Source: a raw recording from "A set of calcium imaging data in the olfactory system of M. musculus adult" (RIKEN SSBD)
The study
In vivo two-photon GCaMP imaging of the adult mouse olfactory system (sensory neurons, their axon terminals in olfactory bulb glomeruli, and mitral/tufted cells), comparing activity during nasal airflow and during odors at several dilutions.

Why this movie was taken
It is trial 4 at airflow rate 50 (probably mL/min) in field posterior1, one of a series of repeated trials at rates including 50, 100, 200 and 300. It shows olfactory sensory neuron axon terminals in glomeruli; the GCaMP variant is not recorded. Both panels show the same 509 x 509 µm field (1.99 µm per pixel). Left: fluorescence, fixed contrast, lightly smoothed. Right: dF/F against the mean of 0-9 s, 4 µm blur: black no change, red +12%, yellow +32%, white +60% or more, blue -10%, cyan -20%. There are 104 frames, 0.429 s apart, from 0.0 to 44.2 s, as a 3-frame running mean. Stimulus times are not recorded; onset near 13 s is inferred from sampled trials of the series, and the end is unknown. No motion or bleaching correction; detector offset not subtracted. Single sniffs cannot be resolved, and fast flicker or banding may be aliasing. The recording was not chosen for its content and may be uneventful.

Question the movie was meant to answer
Does calcium signal in the sensory axon terminals change during nasal airflow at this rate, and if so when and in which glomeruli?

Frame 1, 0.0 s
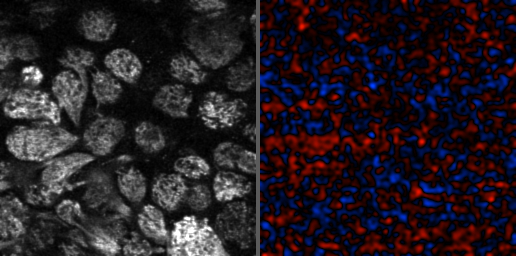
Olfactory sensory neurons in the nose send their axons to the surface of the olfactory bulb, where those expressing the same odorant receptor typically converge on a pair of glomeruli, one in each half of the bulb (PMC7073388), and release glutamate onto mitral, tufted and periglomerular cells. Here the GCaMP-filled axon terminals form some thirty rounded or tapering glomeruli, each a mottled neuropil of bright terminals around darker gaps, which probably hold unlabelled dendrites. The dark surroundings fit periglomerular cell bodies, which carry no sensor, and the streaks running into several lower glomeruli are probably incoming axon bundles.

When spikes reach the terminals, calcium enters through voltage-gated channels and GCaMP brightens. Many sensory neurons are thought to be intrinsically mechanosensitive and driven by nasal airflow as well as odor (PMC5906445), so airflow alone might drive some glomeruli; this trial tests which ones, and when, at a low rate.

For now the terminals are at rest, before the inferred airflow onset. Resting brightness differs between glomeruli, which may reflect sensor level, axon density, depth or tonic activity, so a bright glomerulus is not necessarily an active one. Departures from baseline are weak and scattered, and the faint bands cross glomeruli and gaps alike, so they suggest scan-time aliasing or slight brain movement rather than glomerulus-specific input.

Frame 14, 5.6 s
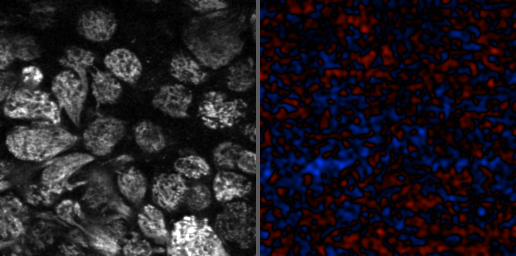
The sensory axon terminals stay at rest, with no glomerulus showing a sustained calcium change before the inferred airflow onset. Their brightness and fine neuropil texture are almost the same at 5.6 s as at the start, so the tissue is also holding steady in the focal plane.

The terminals' signal wanders by only about 10% either way. A weak rise spreads over several neighbouring glomeruli and the gaps between them near 1.7 s and is largely gone by 2.6 s. At 5.6 s a shallow dip is deepest over one elongated, tapering glomerulus, but it continues faintly beyond its border. Neither lasts or respects glomerular outlines, as input from one receptor type should, so I would not call either a response. Small shared fluctuations could still reflect spontaneous or breathing-linked firing, but slow sampling, slight brain movement or noise would look much the same. This wandering sets the level that any airflow response must exceed.

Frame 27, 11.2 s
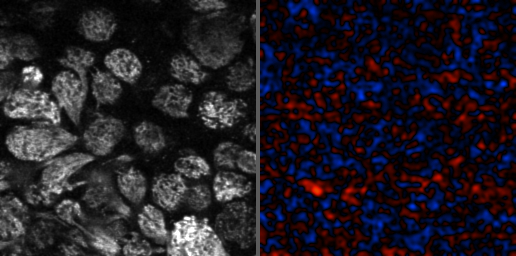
The sensory axon terminals remain near their resting calcium level up to 11.2 s, still ahead of the inferred airflow onset, and no glomerulus begins a sustained rise. The clearest change is a shallow, shared dip at 8.6 s. It covers much of the field but is strongest over the large elongated glomerulus and one rounded glomerulus further up, and it has mostly faded by 10.3 s.

The dip follows some glomeruli better than the earlier fluctuations did, so a brief lull in spontaneous or breathing-linked firing is possible. A small focal shift or aliasing could look the same, and because the detector offset was not subtracted, a field-wide dip would show more over bright glomeruli than over dim gaps.

At 11.2 s a small rise appears at the ragged lower edge of a tapering glomerulus, within a faint band crossing its neighbours. Slight tissue movement at that edge is as likely as calcium entry, unless the rise persists.

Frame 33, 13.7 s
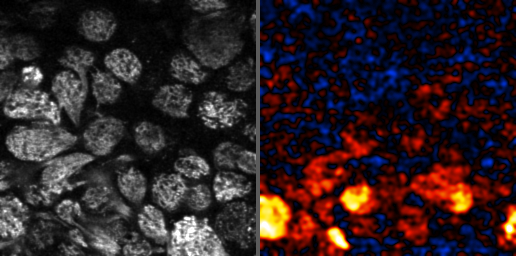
Calcium now rises sharply in the sensory axon terminals of a subset of glomeruli, close to the inferred airflow onset. After a faint shared dip at 12.4–12.9 s, signal first appears at 13.3 s. By 13.7 s the glomerulus at the lower left edge, a small one beside the axon streaks and one at the lower right edge average about 35–45% above baseline, and two dim rounded glomeruli about 25–30%. The tapering glomerulus and several neighbours rise more weakly, while the upper glomeruli stay near rest.

The rises follow glomerular outlines and neighbouring shapes hold still, which argues for spikes invading the terminals rather than movement. The very bright lower glomerulus barely changes while dim ones respond, so resting brightness does not predict recruitment. The same map recurs in the other trials at this rate, so the recruitment belongs to the stimulus. It would fit receptor types differing in flow sensitivity, but trace odor in the airstream could do the same. The running mean blurs the exact onset.

The small rise noted at 11.2 s had faded by 12.0 s, so it was not an early response.

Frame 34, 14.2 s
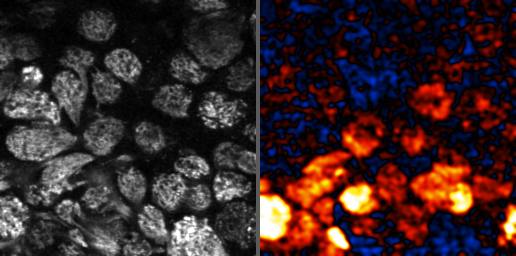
Airflow-linked input is building and reaching more glomeruli. Terminals in the strongest responders, including the lower-left-edge glomerulus, the rounded one among the axon streaks and the small one below it, now average about 50–55% above baseline, with parts at the top of the display range. The tapering glomerulus climbs to roughly 13–20%. Three glomeruli in the middle of the field, only patchy at 13.7 s, now show rises of 8–10% that fill out their outlines, so calcium is probably entering terminals across each one. The oval glomerulus beside the very bright lower one also rises by about 7%.

This looks like graded recruitment, with sensory neurons of different receptor types driven to different degrees. The weaker glomeruli need not have started later, since a small rise takes longer to clear the noise and the running mean blurs timing. The middle rounded glomerulus is strongest along its lower rim, perhaps because its active terminals are unevenly spread.

Most upper glomeruli stay near rest, and the very bright lower one dips slightly. That dip is within earlier wandering, so I would not call it suppression.

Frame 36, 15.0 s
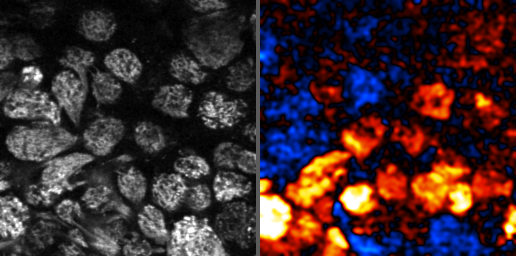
The sensory terminals are now separating into different time courses. Calcium has climbed further in several slower or weaker glomeruli and is levelling off there: the tapering one reaches roughly 20–27%, and the small oval one right of the axon streaks fills out to about 13%. The small, early responder beside the streaks instead falls from about 54% to 40%, and the one at the lower right edge from about 50% to 42%. Their receptor neurons may be adapting, or local feedback may be limiting calcium entry. The strongest glomeruli stay near the top of the display range, so their peaks cannot be judged.

A decrease of about 5–8% also develops over a rounded upper glomerulus, the large elongated one, the blocky one above it and the very bright lower one. The rounded upper one leads, having begun to fall by 14.6 s, about a second after the excitation. The decreases follow glomerular outlines and recur in the same glomeruli in the other trials at this rate, so they are probably linked to the airflow. Reduced tonic firing, or presynaptic inhibition by periglomerular and short-axon cells, could lower terminal calcium in this way.

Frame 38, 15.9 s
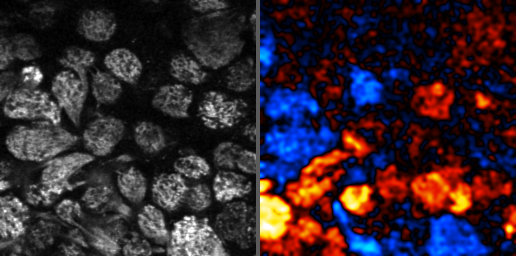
The airflow-driven calcium signal has passed its peak and is now falling in nearly all responding glomeruli. The lower-left-edge glomerulus drops from about 57% to 44% and the rounded one among the axon streaks from about 50% to 32%. The tapering glomerulus turns over too, and the small early responder fades further, to about 13%. The middle rounded glomerulus keeps a clear signal only along its lower rim, while its neighbour to the right is almost back to baseline. A small structure at the left edge is the exception: it has risen slowly and sits on a plateau near 40%.

Calcium is therefore probably being cleared faster than spikes bring it in. At higher flow rates in this field the same glomeruli stay active until about 23 s, so if this pulse lasts as long, the air is still flowing and the decline reflects adaptation of receptor neurons or growing presynaptic inhibition.

The decreases deepen meanwhile to about 9–11% over the elongated, blocky, rounded upper and very bright lower glomeruli, and to about 15% along an axon bundle. Several other upper glomeruli stay within 3% of rest, so a shared focal or blood-volume change is unlikely and receptor-specific loss of tonic input fits better.

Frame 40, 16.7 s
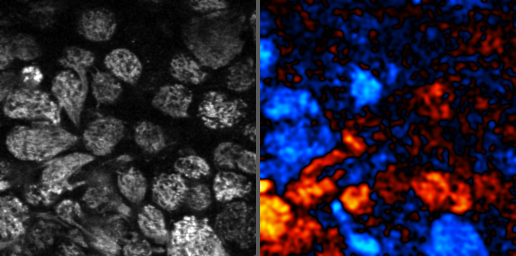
The sensory terminals keep losing calcium as the response to airflow wanes, but at different rates. The lower-left-edge glomerulus falls from about 44% to 25% above baseline, and the rounded one among the axon streaks from about 32% to 16%. The responder at the lower right edge is almost back to rest, while the small structure at the left edge still holds near 40%. In an adjacent pair further in, the smaller, dimmer glomerulus drops from about 24% to 11%, while its larger neighbour falls much less and the two become nearly equal. A purely shared focal or blood-volume change would not produce such differences, so firing probably wanes at different rates across receptor types, though sensor kinetics also shape the decay.

The decreases persist at about 10–15% in the rounded upper, blocky, elongated and very bright lower glomeruli, with stable outlines. The axon bundle stays low too, by about 16% in its brightest part, and does so in the other trials. Presynaptic inhibition acts at terminals, so a dip along axons fits reduced spiking in the nose better.

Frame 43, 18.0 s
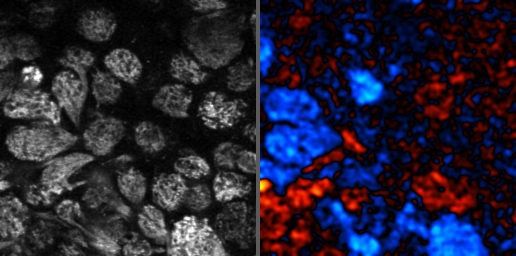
The sensory terminals are returning toward resting calcium, so the excitation is now weak even though the air may still be flowing. The lower-left-edge glomerulus falls from about 25% above baseline to 6%, and the rounded one among the axon streaks from about 16% to 5%. The ragged lower part of the tapering glomerulus declines less, from 13% to 7%, and now matches the lower-left one, which had been much stronger. The left-edge structure is slowest, still at about 27%. Adaptation of the receptor neurons plus calcium extrusion and sensor decay could explain this, with firing probably lingering longer in some receptor types.

The residual signal in the middle rounded glomerulus and upper tapering one lies along narrow rims. These rims respond in the other trials too, and more strongly at higher flow, so active terminals are probably unevenly spread within each glomerulus.

The decreases persist as the rises fade. In the elongated glomerulus the dip, about 10%, now fills the outline to its tapered tip, which fits reduced tonic firing or presynaptic inhibition outlasting the excitation.

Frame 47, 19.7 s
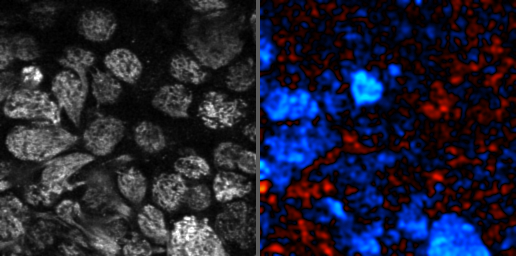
The airflow-driven excitation has almost run out, while the decreases outlast it. Terminals in the lower-left-edge glomerulus break up into weak patches around baseline, and the rounded responder among the axon streaks is back within the noise. The larger glomerulus of the lower right pair drops to scattered spots. Calcium lingers a little in the ragged lower tapering glomerulus, at about 3%, and clearly in the small structure at the left edge, which falls from about 27% to 15%. This slow tail recurs in other trials and probably reflects residual firing or slow clearance.

The decreases now diverge. The rounded upper glomerulus deepens slightly, to about 17%, while the elongated one becomes patchier and shallower. The oval one beside the very bright lower glomerulus, which had briefly risen by about 7% near 14 s, is now about 8% below baseline, so one glomerulus can pass from weak excitation to a decrease. Uniform bleaching would not do this; reduced tonic firing or lasting presynaptic inhibition could.

The thin rim signal along the middle rounded glomerulus has faded to a trace, as a dwindling response in a few active terminals would.

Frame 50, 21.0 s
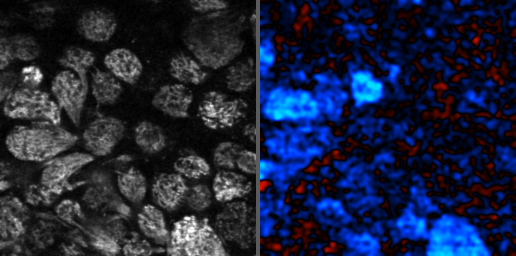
The airflow-driven excitation is now almost gone, and reduced terminal calcium dominates. The ragged lower part of the tapering glomerulus is back within the noise, and the small left-edge structure slips from about 15% to 8% above baseline. Terminals that had been most excited, at the lower left edge and among the axon streaks, now undershoot their baseline by about 4–5%, as adapted neurons firing below their resting rate would.

The decreases sort by glomerulus. The blocky one just above the elongated glomerulus deepens from about 11% to 15% below baseline, mostly by 20.6 s, the teardrop-shaped one from 4% to 8%, and the very bright lower one slightly. The rounded upper one holds near 17%, while the elongated one stays patchy and shallower. Neighbouring terminals differing this way fits receptor-specific loss of tonic firing or lingering presynaptic inhibition, and the same ranking appears in the other trials. Several upper glomeruli show only slight dimming, so general bleaching adds little.

The dip along the axon bundle holds near 11%, weaker than its 16% trough. A matching dip in other trials keeps reduced axonal spiking likelier than a local tissue shift.

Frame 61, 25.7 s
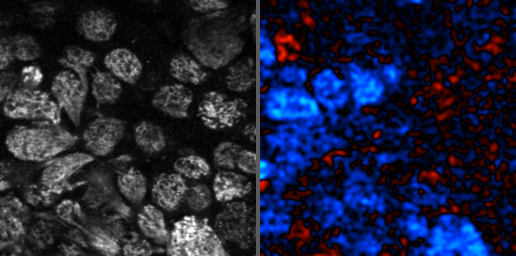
The airflow-driven excitation stays over, and reduced terminal calcium is beginning to ease. The rounded upper glomerulus partly recovers, from about 17% below baseline to 11–13%, mostly after 23.6 s, while the teardrop-shaped, blocky and very bright lower glomeruli stay close to where they were at 21–22 s. At higher rates in this field the excitation ends abruptly at 23–24 s and the rounded upper glomerulus then starts to recover, so the airflow has probably stopped in this trial too and tonic firing is resuming at a pace that differs between receptor types. Former responders at the lower left edge and among the axon streaks reach their lowest point, about 7–8% below baseline near 25 s.

A dim upper-left glomerulus brightens gradually from 24.0 s, to about 10% in its brightest patch. A similarly late rise recurs there in the other trials, so it is not spontaneous; a delayed or rebound response and a repeatable local shift are both possible.

The ragged lower tapering glomerulus brightens weakly at 22.7–24.0 s and fades again, too little to call a second response.

The left-edge structure stays about 7–10% up. Its slow decay appears in other trials too and is longer at higher flow, which favours slow calcium clearance or lingering firing.

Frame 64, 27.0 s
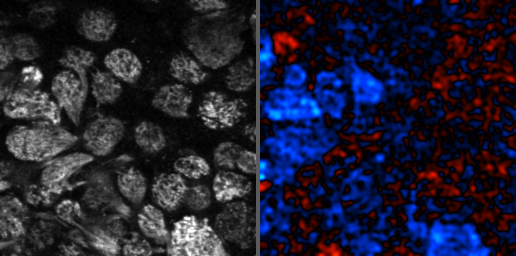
The reduced calcium signal is easing in several glomeruli at once, with no return of airflow-driven excitation. The teardrop-shaped glomerulus, filled by a dip of about 9% at 25.7 s, breaks up into a partial, patchy outline at about 5% by 27.0 s. The very bright lower glomerulus recovers from 11% to 7% and the blocky one from 13% to 10%, and the dip around the axon streaks thins. The rounded upper glomerulus also eases, to about 9% below baseline, and the undershoot in the former responders halves.

Bleaching cannot reverse like this. The recovery follows the time at which airflow ends in higher-rate recordings of this field, so tonic firing is probably returning or presynaptic inhibition lifting. However, weak positive flecks spread at the same time across glomeruli and gaps on the opposite side of the field, so part of it is probably a shared focal or aliasing fluctuation.

The dim upper-left glomerulus holds its rise, about 10% in the brightest patch, now for about 3 s. A small patch at the bottom edge brightens similarly from 26.2 s, but it is too small and brief to call renewed input.

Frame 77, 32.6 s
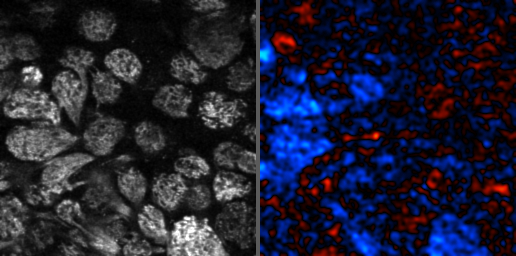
The sensory terminals show no renewed airflow-driven excitation, and reduced calcium signal narrows to a few glomeruli. The teardrop-shaped glomerulus returns to within about 3% of baseline by 30 s, and the former responders lose their undershoot. The rounded upper one keeps easing, from about 9% to 7–8% below baseline, and is the fastest to recover of the deepest dips. The elongated and blocky ones stay roughly 8–10% down and the very bright lower one 6–7%. Such lasting dips, nearly 20 s after the inferred onset, could reflect slow recovery of tonic firing or presynaptic inhibition. How long they last differs between otherwise similar trials, though, so bleaching or slow focal change may sustain the late part.

The ragged lower tapering glomerulus brightens in patches from 30.0 to 31.8 s, averaging only 3–4%, then fades, as it did around 23 s. Weak spontaneous firing is possible. A rim also brightens slightly along its upper border, where terminals had responded to the airflow.

The dim upper-left glomerulus's rise shrinks toward a ring beside a persistently dim strip, which could be local drift. The left-edge structure's rise is gone.

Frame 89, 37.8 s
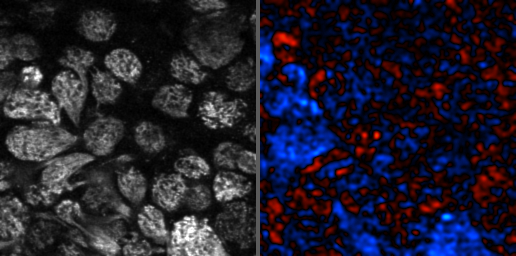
The sensory terminals remain without airflow-driven excitation, and two more of the decreases recover. The rounded upper glomerulus climbs steadily, from about 7% below baseline at 35 s to 3% at 37.8 s, where it is almost indistinguishable from the noise. The blocky one eases from about 9% to 6% and turns patchy, while the elongated one is still roughly 6–8% down and the very bright lower one about 7%. Bleaching cannot recover, so tonic firing may be resuming, or presynaptic inhibition lifting, at different times in different receptor types.

The weak rise along the upper border of the tapering glomerulus consolidates into a continuous strip, with a parallel dim strip beside it by 37.8 s, and the small very bright upper glomerulus dims as a crescent rather than throughout. One-sided edges suggest slight displacement. The tissue has moved sideways by only about 0.2–0.3 µm, however, too little to dim a whole glomerulus or make all of the strip, so lingering calcium in the border terminals may contribute.

A glomerulus near the right edge brightens weakly at 36.9–37.8 s, too little to call renewed input.

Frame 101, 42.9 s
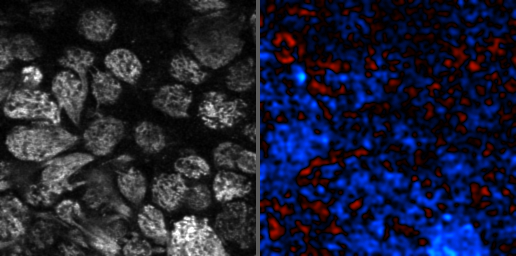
The sensory terminals stay free of any airflow-like excitation, so the clear calcium response in this trial remains the brief one that began near 13.3 s and had largely decayed by 18–20 s. The very bright lower glomerulus is still roughly 6–9% below baseline within its outline. The elongated one becomes patchier and shallower, about 5%, by 42 s but partly refills to 7% by 42.9 s. The blocky and rounded upper ones come within about 1–4% of baseline at 42 s, so their decreases are nearly over. The lasting dips could mean reduced tonic firing, but bleaching or focal drift could sustain them too.

The glomerulus near the right edge keeps a weak, fluctuating rise until 41.2 s, averaging at most 4%, then loses it. It lasted longer than I first judged, so weak spontaneous firing is possible.

The narrow rim along the tapering glomerulus and the one-sided dimming of the small very bright upper one remain, consistent with slight displacement or, at the rim, lingering calcium. The shallow dip spreading across lower-middle glomeruli and gaps at 42.9 s is probably a shared fluctuation, not synaptic suppression.

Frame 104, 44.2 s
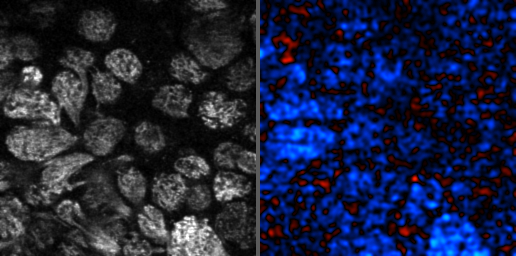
The sensory terminals end the trial without renewed airflow-driven excitation, and a slight dimming spreads through the field. The elongated glomerulus goes from about 7% to 9% below baseline, the blocky one from 4% to 7%, and the very bright lower one stays near 10%. Many glomeruli that never dipped also sit 3–5% down since about 42.9 s, and level bands cross the field, so this late change is probably a shared scanning or focal fluctuation rather than a new decrease in the blocky and elongated terminals.

Over the whole trial, then, this low airflow rate was followed by one brief, selective calcium rise, strongest in the lower-left-edge glomerulus and the small and rounded ones by the axon streaks, and by slower decreases in a different set of glomeruli. Both maps recur in the other trials at this rate, so both are probably driven by the airflow. Flow-sensitive receptor neurons could explain the excitation, but trace odor could too, and whether the decreases come from reduced firing in the nose or presynaptic inhibition in the bulb is not shown.

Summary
Olfactory sensory neurons sharing a receptor send their axons to shared glomeruli, where spikes admit calcium into the terminals, brighten GCaMP and drive glutamate release. Until about 13 s the terminals stayed near rest, with only shallow, shared fluctuations. At 13.3 s calcium began rising in a subset of glomeruli. By 14.2 s the lower-left-edge glomerulus, the rounded one among the axon streaks and the small one below it averaged about 50–55% above baseline or more, while the tapering glomerulus and several others rose less and most upper ones stayed near rest. The small responder was fading by 15.0 s; nearly all were falling by 15.9 s and near rest by 18–20 s, except a slow left-edge structure. The strongest then undershot by 5–8% until about 26 s. At higher rates in this field excitation lasts until about 23 s, so the decline here probably reflects adaptation or presynaptic inhibition during continuing airflow. Decreases of 10–17% developed from about 15 s in the rounded upper, elongated, blocky and very bright lower glomeruli and eased from about 24 s, though some persisted weakly to the end.

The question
Yes: terminal calcium changed, selectively and briefly. It rose from 13.3 s, was strongest around 14–15 s and had largely gone by 18–20 s. The frames at 13.7 and 14.2 s show which glomeruli responded: strongly at the lower left edge, among and below the axon streaks, in the smaller of the lower right pair and at the lower right edge; more weakly in the tapering and middle glomeruli. Frames at 0.0 and 11.2 s show the quiet baseline, and 18.0 s the decay. A second set of glomeruli lost calcium, clearest at 18–24 s. Both maps repeat in the other three trials at this rate, so both are probably airflow-driven. The answer is still partial: airflow timing is inferred, trace odor is not excluded, and decreases after about 30 s vary between trials.

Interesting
1. Several of the strongest responders were dim at rest. The rounded glomerulus among the axon streaks stands out clearly at 14.2 s, but barely at 0.0 or 44.2 s. Low tonic firing may leave more room for calcium to rise, though a low baseline also inflates dF/F. The observation is firm, its meaning uncertain. Compare offset-corrected absolute changes, sensor levels and dose-response curves.

2. Dips outlined certain glomeruli, began about 1–2 s after the excitation and outlasted it. They recur in the same glomeruli in every trial examined, do not track resting brightness and are too large for the sideways movement present, so I am fairly confident they are real. An axon bundle dips as well, which favours reduced firing in the nose. GABA-B inhibition of these terminals is thought to be largely intraglomerular (PMC7335155), so it explains decreases without prior excitation less easily; D2 inhibition by short-axon cells, which link many glomeruli (PMC7304284), remains possible. Test with a calcium-insensitive marker, no-airflow trials, receptor blockers and imaging of the sensory neurons in the nose.

3. Response dynamics differed. The small glomerulus faded while the tapering one held, the lower right pair decayed unequally, and an oval glomerulus rose by 7% before falling about 10% below baseline. One middle glomerulus that rises here is pushed below baseline at a higher rate. Receptor types may differ in flow sensitivity or adaptation. I am fairly confident that kinetics differ, but not why. Test with faster imaging, purified air at several rates, and loss of Cnga2 or the responding receptors.

